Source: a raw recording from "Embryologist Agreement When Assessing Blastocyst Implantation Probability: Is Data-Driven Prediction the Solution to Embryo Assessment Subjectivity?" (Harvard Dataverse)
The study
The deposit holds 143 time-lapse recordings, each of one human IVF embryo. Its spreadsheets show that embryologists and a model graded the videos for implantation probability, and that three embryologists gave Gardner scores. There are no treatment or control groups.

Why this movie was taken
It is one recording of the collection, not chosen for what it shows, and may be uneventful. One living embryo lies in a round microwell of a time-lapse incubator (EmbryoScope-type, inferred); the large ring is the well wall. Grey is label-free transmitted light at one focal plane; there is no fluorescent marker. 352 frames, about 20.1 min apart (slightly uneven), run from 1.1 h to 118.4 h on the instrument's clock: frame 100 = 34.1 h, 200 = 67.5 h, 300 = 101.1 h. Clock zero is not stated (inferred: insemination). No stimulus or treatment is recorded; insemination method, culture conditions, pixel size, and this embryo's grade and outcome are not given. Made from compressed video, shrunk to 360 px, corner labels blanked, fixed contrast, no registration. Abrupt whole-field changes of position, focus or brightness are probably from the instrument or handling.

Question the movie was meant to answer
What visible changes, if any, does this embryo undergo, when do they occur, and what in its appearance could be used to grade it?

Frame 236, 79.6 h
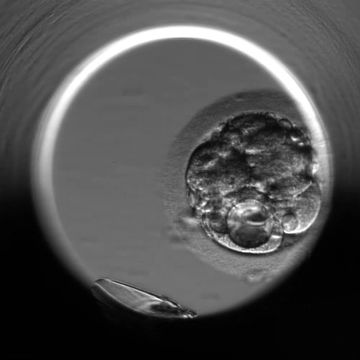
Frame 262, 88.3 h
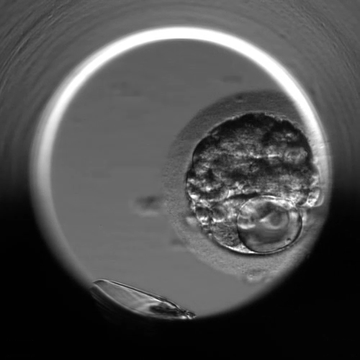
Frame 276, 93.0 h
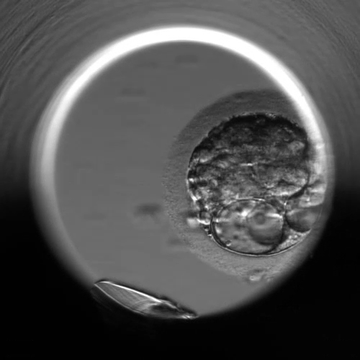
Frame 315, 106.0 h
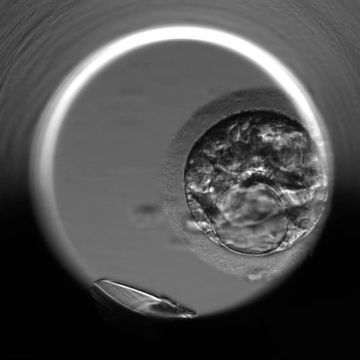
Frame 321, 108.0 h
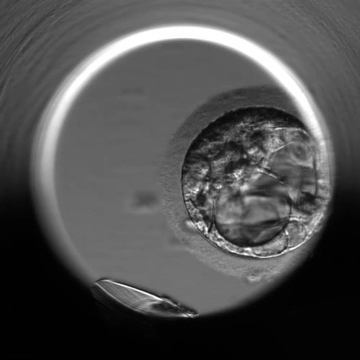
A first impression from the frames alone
Possible division in which one product keeps nearly all the vacuole. Frames: granular cytoplasm lies on one side of the vacuole at 84.6-88.3 h. By 91.3 h a narrow waist separates the vacuole from a new smooth round body, and by 93.0-94.7 h the granular wedge lies on the opposite side, next to that body. The notes also find that the body later becomes granular and flattens. Inference: cytokinesis may leave the vacuole in one product and give a sister nearly free of it, which would be a way to dispose of a defect. Whole-cell rotation beside a pre-existing neighbour would give a similar change of sides.

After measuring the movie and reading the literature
Vacuole-filled embryo cell appears to divide unevenly
In one human IVF embryo on day 4, a single outer cell almost filled by a large fluid bubble appears to pinch in two within about 40 minutes, leaving the bubble on one side and a smaller body without a visible bubble beside it.

This concerns one event in one embryo, and the decisive tests, two nuclei and other focal planes, cannot be run on this file. On day 4 an outer blastomere lies beside the compacted mass, its body almost filled by a vacuole that grew from about 72 h. The first reader suggested that it divides and leaves nearly all the vacuole in one product.

The visible sequence holds. Until frame 265 the granular cytoplasm lies left of the vacuole and the gap to the right looks empty. Over 266-267 the wedge thins and the outline rounds. At 268 a granular patch and a curved line appear inside the still-single outline. At 269 a deep notch separates the vacuolated profile from a new rounded body, at 270 a cleft lies between them, and by 271 it is closing to a flat contact. A patch at the body site correlates with earlier frames at 0.88 in frame 268 and 0.23 in 269. With a held-out baseline the fall is weaker, 0.97 to 0.57, but still the largest there in frames 256-291. Such drops are uncommon (16 of 2,162 stable patch-frames) but not unique to this moment. Drift and background are flat. The first cleavage has the same tempo by eye, though only one of three patches shows it.

The main rival is a neighbour re-emerging. A granular blastomere held this corner until about frame 246 and then withdrew into the mass. I expected the edge of the mass to stay still while the body appeared; patches on it do not. A hidden out-of-focus cell and an anucleate fragment also remain possible. The patch seen inside the vacuolated cell one frame before the notch still favours division, at about 65%.

The vacuole's profile is about 2,900 px2 before and after by rough hand fits, and no vacuole is visible in the smaller body. One-sided inheritance is thus seen in one plane only. Display processing cannot create the notch: it is plain in unenhanced frames. But a single plane can hide a neighbour or part of a vacuole, and 20-min steps can miss the linking moments. Disposal of a defect is not supported, since the vacuolated product keeps cytoplasm and persists. A vacuole wider than half the cell would stay on one side by geometry (inference). The body's entry into trophectoderm is not shown; identity is lost at 316-320.

None of three other movies has a comparable cell. The record does not mention the event, and the paper could not be read. The nearest study follows vacuole-containing cells through compaction, and the passages read do not describe their division. What remains is one plausible, mechanically expected case.

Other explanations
1. A neighbour re-emerges, or the cell rotates beside it; about 20%. For: a granular blastomere filled this site until about frame 246 and withdrew upwards over 246-258. The edge of the compacted mass is not stable: its upper-right patch correlates 0.14, 0.11 and 0.01 with preceding frames at 268-270 and its middle patch 0.58, 0.29 and 0.05. A faint out-of-focus cell in the gap at 262-268 cannot be excluded. Against: the granular patch and internal line appear inside the vacuolated cell's outline one frame before the body, and rotation alone gives no notch. By eye the general outline of the mass stays in place.

2. Anucleate bleb or fragment; about 14%. For: the embryo fragmented heavily at 34-41 h, a thin sac is present at 269, no nucleus is seen. Against: the body is large, lasts about 14-15 h, and becomes granular.

3. Focus, registration or compression artefact; about 1%. Shift and background are flat.

4. The vacuole is an early blastocoel pocket. It changes the meaning, not the notch. It grows inside one cell's outline at 210-262, which favours an intracellular vacuole.

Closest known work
Nearest, PMC9627164 (passages read). Same: time-lapse of human embryos with day 3-4 vacuoles, and tracking of vacuole-containing cells; in 480 of 600 vacuole-positive embryos that compacted, those cells were left out of compaction, which the authors interpret as self-correction. Differs: it scores whether whole cells take part in compaction; the passages read do not describe a vacuolated cell dividing or which product receives the vacuole. What is left as new is one candidate division of such a cell.

PMC7571684 (passages read). Same: large refractile bodies in human blastomeres followed through divisions to ICM or trophectoderm. Differs: solid bodies formed in oocytes, defined as over 5 um, used as markers; no disposal claim.

PMC8000546 and PMC7022257 (abstracts only): vacuoles or morphological anomalies in cat embryos; different question.

Zhang 2019, Mayer 2018 and Lagalla 2017 were seen only as citations in PMC9627164 and not opened.

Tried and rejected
- First gap patch, texture and frame-difference measures: showed no step. The patch sat below the body, so it was replaced after the body had been located by eye; that choice favours finding a step.
- The a check baseline included frames 250-264, so agreement within those frames is partly built in. A held-out baseline gave a weaker drop (0.57, not 0.23).
- My earlier argument that the edge of the compacted mass does not move was by eye. Patches on it change strongly in the same frames, so I withdraw it as a firm exclusion of an emerging neighbour.
- First-cleavage control by patch: clear at 1 of 3 sites.
- Ellipse areas are hand fits and only a rough size check.
- Two nuclei: looked for, none resolvable.
- Following body and vacuole to the end: identity lost at 316-320.
- Searches for one-sided inheritance of a vacuole found no direct report; searches cover open papers by title and abstract only.

